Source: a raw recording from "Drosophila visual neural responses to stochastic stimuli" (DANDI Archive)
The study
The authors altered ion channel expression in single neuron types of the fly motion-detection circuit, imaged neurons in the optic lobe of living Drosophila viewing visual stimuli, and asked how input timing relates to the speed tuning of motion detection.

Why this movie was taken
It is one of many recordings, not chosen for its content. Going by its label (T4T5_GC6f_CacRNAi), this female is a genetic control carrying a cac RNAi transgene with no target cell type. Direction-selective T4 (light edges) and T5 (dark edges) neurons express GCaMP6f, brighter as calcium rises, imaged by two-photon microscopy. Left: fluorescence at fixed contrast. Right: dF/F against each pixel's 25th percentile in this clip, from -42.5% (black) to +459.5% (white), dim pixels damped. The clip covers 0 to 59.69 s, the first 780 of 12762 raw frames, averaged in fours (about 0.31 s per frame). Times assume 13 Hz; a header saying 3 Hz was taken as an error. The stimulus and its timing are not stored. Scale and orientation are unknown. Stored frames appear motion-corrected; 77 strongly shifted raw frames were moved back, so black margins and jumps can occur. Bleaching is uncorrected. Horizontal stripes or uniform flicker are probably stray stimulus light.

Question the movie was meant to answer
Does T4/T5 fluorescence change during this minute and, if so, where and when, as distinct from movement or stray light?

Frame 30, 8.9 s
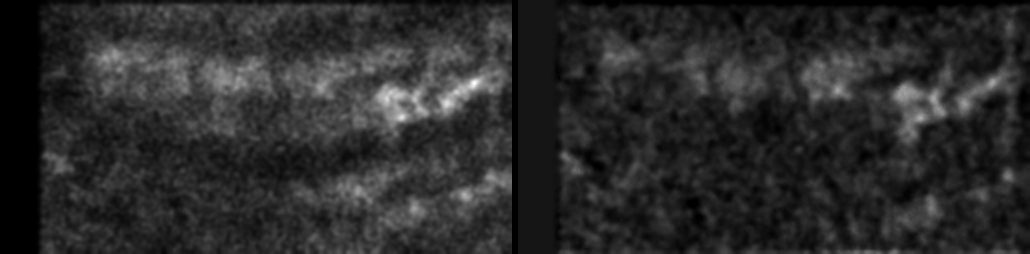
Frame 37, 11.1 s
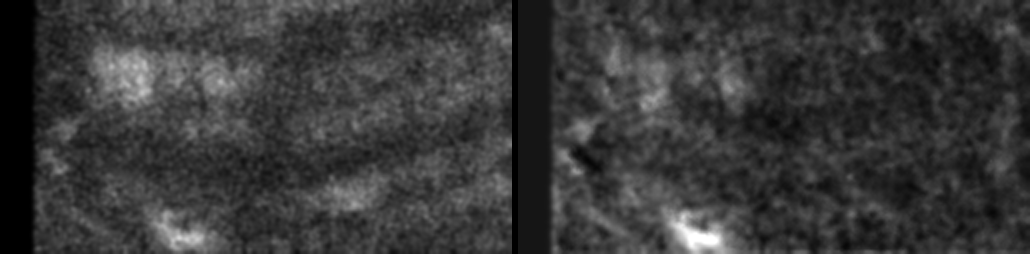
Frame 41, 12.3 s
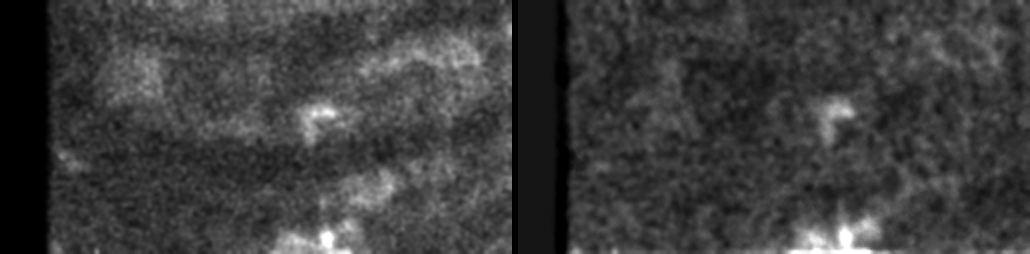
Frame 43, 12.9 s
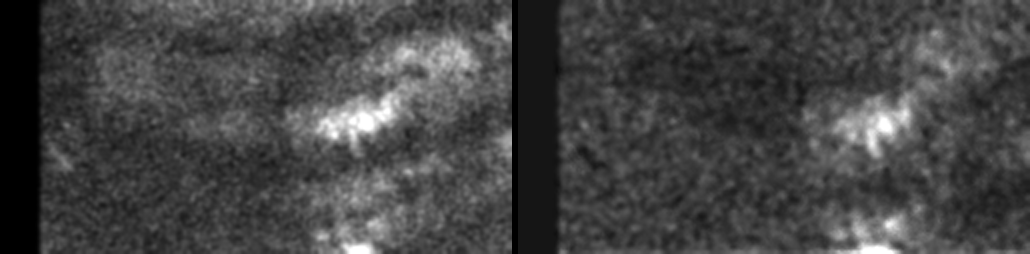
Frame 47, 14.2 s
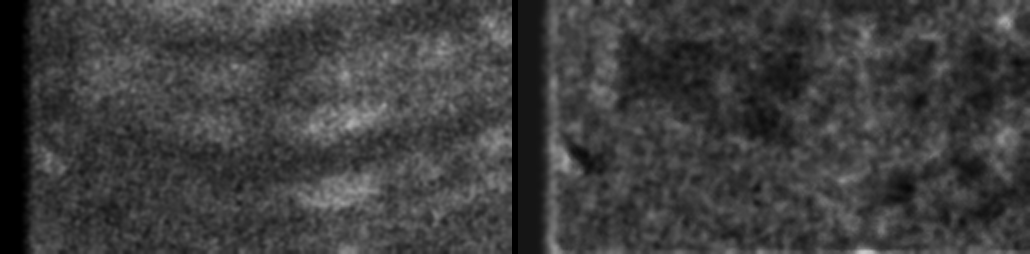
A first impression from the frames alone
Same arbors fire early in the outward light edge and again at the end of the inward one, out of order with their neighbours. Frames: the close-ups at 8.9 s and 37.2 s show almost the same set of processes: a cluster with a downward trunk, a short strut and an oblique strip. They rise within about a second of the brightening at 8 s, before the outward wave starts beside the margin. They rise again at 36.9 s, after the inward sweep has ended beside the margin. Arbors slightly nearer the margin keep the expected order, active near 12.9 s (outward) and 34.5 s (inward). The two times look mirror-symmetric, as if this group views the screen position where the outward edge starts and the inward edge ends. Inference: the group may be poorly direction-selective, with receptive fields displaced from the neighbouring map, or it may belong to another layer or a folded part of the map. A transient when the edge appears or stops at the screen border is the main ordinary explanation. The response also lasts longer after the inward edge (to about 38.5 s) than after the outward one (mostly gone by 9.8 s).

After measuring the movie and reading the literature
Neighbouring motion-cell patches fire at opposite sweep ends
In this fly one patch of motion-sensing nerve branches lights up about a second after a bright edge starts moving one way and again near the end of the opposite sweep, about 3 to 4 seconds out of step with the patch beside it; one of five other flies shows the same pairing, and the cause, perhaps simply which part of the screen each patch views, is untested.

T4 and T5 cells form a map of visual space, so a bright edge crossing the screen should light neighbouring arbors one after another. In this fly that order breaks at one place. Along the lower edge of the upper band, peak time advances to 12.9 s in the outward sweep and drops to 8.9 s within 15 pixels; inward, it runs back to 34.2 s and jumps to 37.5 s. The arbors beyond the border are the same both times: their maps match best at zero shift (r 0.91), with Dice overlap 0.83 against at most 0.12 with the neighbours' light-edge maps.

What cannot be decided comes first. There is no stimulus log, no receptive-field map and only one inward light sweep, so the cause is untested. The available test, dark edges, went against the simplest reading: of five border pairs with enough dark signal, none repeats the light-edge jump. The group fires at both light onsets in the clip, at 8.3 and 57.2 s, and at the single inward end.

Details of the first account need correction. The inward response is larger, not longer; both last about 1.7-1.8 s at half height, and the end burst begins while the screen is still filling. The pairing is regional: 35 of 60 early tiles fire late inward.

Among the other flies, one of five shows the pairing. In that unmanipulated Mi1-driver fly 16 of 17 early tiles fire late inward, with a similar jump in profile, although the strict neighbour-pair count there is 0 of 404. A second fly contradicts it: none of its 54 early tiles fires late. Three have no early tiles and cannot test it.

The best reading, at about even odds, is position: the group views the end of the path where the outward edge starts and the inward one finishes, and its neighbours the opposite end. Nearly constant sums of peak times agree, but a transient to the edge starting and arriving gives similar sums, and remains the main rival. Retinotopic T4/T5 maps are established (PMC8769539); control T4 cells hardly respond to full-field flashes (PMC13211874). Poor direction selectivity is not special to the group, because neighbours are as bidirectional.

Averaging to 0.31 s cannot create a 3-4 s jump, and movement or saturation is unlikely; the short excerpt limits repetition. The source paper could not be opened, and its Methods may settle the matter. I score this as a real local pattern in this clip, probably an ordinary product of retinotopy and stimulus geometry.

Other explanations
1. Transient to the edge appearing or reaching the screen border (about 0.3). FOR: nearly synchronous rise at first onset (half-rise 8.1-8.8 s); much of the upper strip also lights at both onsets; no clear dark-edge counterpart. AGAINST: the end burst begins before the screen is full and runs from outer to inner part. Control T4 hardly respond to full-field flashes (PMC13211874), though a local edge is not a flash.
2. Poor direction selectivity peculiar to the group (about 0.05). FOR: responses to both directions (455, 793). AGAINST: neighbours are at least as bidirectional (606, 526), so pixels probably pool subtypes.
3. A local fold or developmental error in the map (about 0.05). FOR: abrupt border. AGAINST: similar profile in an unrelated fly; no receptive-field map.
4. Artefact of movement, saturation, stray light or processing (about 0.03). AGAINST: registered footprints match best at zero shift; at most 0.7% of pixels saturated; stray light subtracted. Averaging four raw frames gives 0.31 s bins, far below the 3-4 s jump, and rigid shifts do not change times. Excerpting could mislead differently: the 60 s clip holds only 1 inward light sweep, so reliability is unknown.
5. Another cell type or intermingled layer (about 0.07). Not testable here.

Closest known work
Nearest: PMC8769539 (opened, passages). GCaMP6f in T4/T5 terminals, ON and OFF edges; states that T4/T5 are retinotopically organised and maps receptive-field centres by layer. Same: arbors at different places view different screen positions. Differs: no out-of-order border with paired onset and end bursts in the passages read, and another display. What is left as new is only a local border in light-edge order that dark edges do not share, in one clip with a partial match in one other fly.
PMC13211874 (opened, passages): control T4/T5 hardly respond to full-field flashes; silencing C2/C3 unmasks strong T4 ON responses. Same: bears on the onset-transient rival. Differs: flashes, not edge start or stop.
PMC5047565 (search result only): the abstract describes the lobula plate as a topographic map; no out-of-order responses in the opening shown.

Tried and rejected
A first registration script failed on a library argument and was replaced. Fixed rectangles mixed group and neighbours ('A cluster' peaked at 12.9 s), so footprints were taken from the maps; this selects pixels by the two events compared, so the shift nulls and the unselected tile counts are the fairer tests. Single-peak tiles gave rank correlation -0.45 between outward and inward times, loose because layers mix. A wrapped edge was tested by within-group gradients: as predicted at two of three events here, not in the second fly; dark edges went against it. Constant sums hold for most tiles but not for the early group of rec_15983277. Longer duration after the inward sweep was rejected. Literature searches found no Methods that fix the stimulus.

